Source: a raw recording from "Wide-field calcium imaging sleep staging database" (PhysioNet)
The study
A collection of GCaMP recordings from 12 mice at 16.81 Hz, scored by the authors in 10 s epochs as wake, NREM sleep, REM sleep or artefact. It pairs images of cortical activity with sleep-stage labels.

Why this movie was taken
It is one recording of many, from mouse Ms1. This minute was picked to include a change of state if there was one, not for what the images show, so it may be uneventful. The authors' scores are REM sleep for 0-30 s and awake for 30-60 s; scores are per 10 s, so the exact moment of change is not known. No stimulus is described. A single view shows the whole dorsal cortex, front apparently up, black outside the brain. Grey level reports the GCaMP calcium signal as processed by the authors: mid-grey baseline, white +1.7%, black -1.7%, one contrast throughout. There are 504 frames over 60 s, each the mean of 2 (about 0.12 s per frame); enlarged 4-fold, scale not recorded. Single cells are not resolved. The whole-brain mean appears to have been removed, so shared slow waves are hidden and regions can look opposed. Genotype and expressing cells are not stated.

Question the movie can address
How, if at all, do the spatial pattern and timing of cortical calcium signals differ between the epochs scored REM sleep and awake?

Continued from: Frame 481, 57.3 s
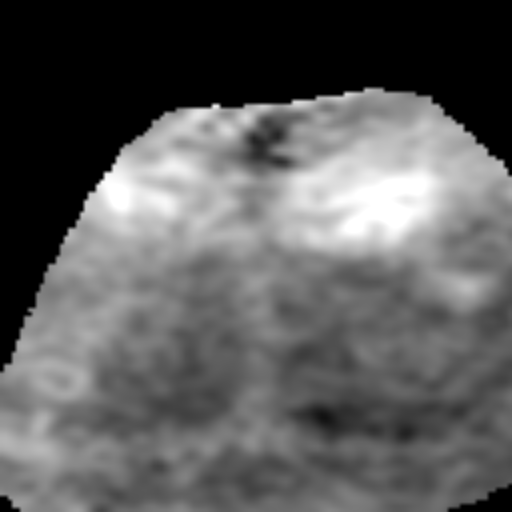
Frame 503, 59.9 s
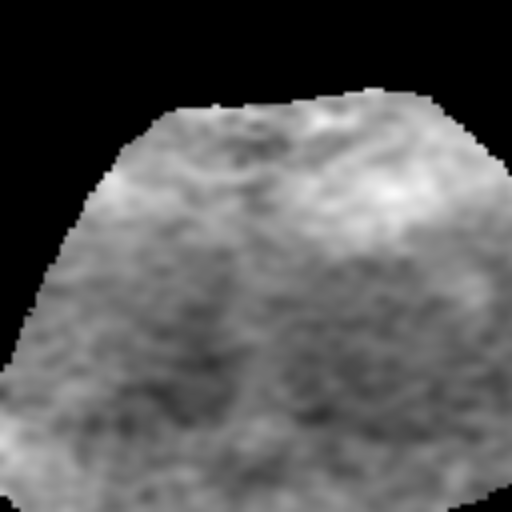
The awake cortex keeps its front-high, posterior-low balance to the end, more than 13 seconds in all. Anterolateral frontal cortex dips and rebrightens together in both hemispheres, with peaks near 57.6, 58.1 and 58.6 s, each lasting a frame or two: the same half-second ripple as before, not separate surges. Beneath it the stronger side holds at a little over 1% above the brain-wide mean, and the weaker side slips from about 0.9 to 0.7%, which suits waning activity in that hemisphere's frontal, probably motor, circuits. At 58.1 s sharp dark spots and a bright strip also appear along the posterior margin and vanish by the next frame, as a brief brain movement would produce. Medial parietal cortex stays low on both sides, and the lateral, probably somatosensory, patch weakens.

Across this minute, REM cortex alternated between weak front-low and posterior-low maps over seconds. Waking added abrupt movement-like events with a deep, transient frontal loss, then a frontal rise stronger and longer than any in REM, with a layout nearly opposite to the front-low REM map. One transition, with the shared signal removed, cannot show that these differences are specific to state.

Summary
The dorsal cortex is a sheet of connected areas whose firing lets in calcium and brightens GCaMP; thalamic and callosal links and neuromodulators set the balance between regions. With the shared signal removed, only relative differences remain. In epochs scored REM (0-30 s), frontal, probably motor, cortex was weakly low to about 6 s, posterior cortex was low at 7-11 s, and the balance alternated again (front-low at 14-21 s, posterior-low at 22.9-27.2 s, front-low from 28 s). Nothing abrupt happened at 30 s. At 33.8 s the posterior margin and anterior midline brightened and frontal cortex fell within about a frame, then plunged by 34.4 s; side-to-side reversals of the posterior margin from 34.6 to 36.9 s suggest that the brain rocked. Frontal cortex then recovered steadily from about 36.7 s, the midline stayed bright to about 46 s, and a weaker event struck at 42.2 s. From 46.5 s anterolateral frontal cortex stayed high and medial parietal cortex low to 59.9 s, the weaker frontal side catching up by 57 s. Probably sustained frontal firing, vascular change and movement overlapped.

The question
The movie answers partly. In REM-scored epochs, differences were mostly weak, broad and bilateral, and switched between front-low and posterior-low every few seconds; frontal cortex stayed between about -0.65 and +0.45% (1 s averages). In wake-scored epochs contrasts were stronger: abrupt events (33.8-36.9, 42.2, 48.8 s), then frontal cortex at +0.9 to +1.2% in the leading hemisphere for over ten seconds. That late map is nearly the reverse of the front-low REM map and only partly resembles the posterior-low one (correlations about -0.8 and 0.5). The direction agrees with other imaging in which motor cortex is suppressed in REM and most active in wake (PMC9653484). In other recordings of this mouse a similar front-low map appeared in REM, but front-high maps appeared in NREM as well as wake, so neither is a clean label of state. Much of the abrupt waking change is probably movement or blood, not firing. One transition, 10 s scores and mean removal cannot establish state specificity or show whether shared slow activity changed.

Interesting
1. Anterolateral frontal cortex stayed high late in wake, first in one hemisphere and then in both. This could reflect motor circuits active during waking behaviour, perhaps one-sided movement at first. Moderately sure of the signal, less of its cause; whisker, face and limb video with haemodynamic-corrected imaging would test it.

2. The sinus-like midline and posterior margin brightened about four seconds after the nominal 30 s boundary, and the midline remained bright for about twelve seconds. A similar margin event occurs when this mouse wakes from NREM in another recording, and once within NREM-scored sleep, perhaps a brief arousal, so it probably marks movement or arousal, not leaving REM. Venous blood volume may also fall: locomotion does this in veins draining to the sagittal sinus (PMC11931294). Fairly sure that non-neuronal signal contributes; reflectance imaging, a calcium-insensitive fluorophore and image registration would separate these causes.

3. REM cortex revisited front-low and posterior-low maps, sometimes with one hemisphere leading (22.1-22.9 s), and once reversed in under a second after more than four stable seconds (27.3-28.0 s). Other work ties bursts of occipital and retrosplenial activity in REM to phasic periods with facial and eye movements (PMC9653484), so these could be phasic-tonic shifts. Low confidence from a few alternations; many REM bouts without mean removal, with eye and whisker tracking and acetylcholine sensors, would test recurrence and drive.

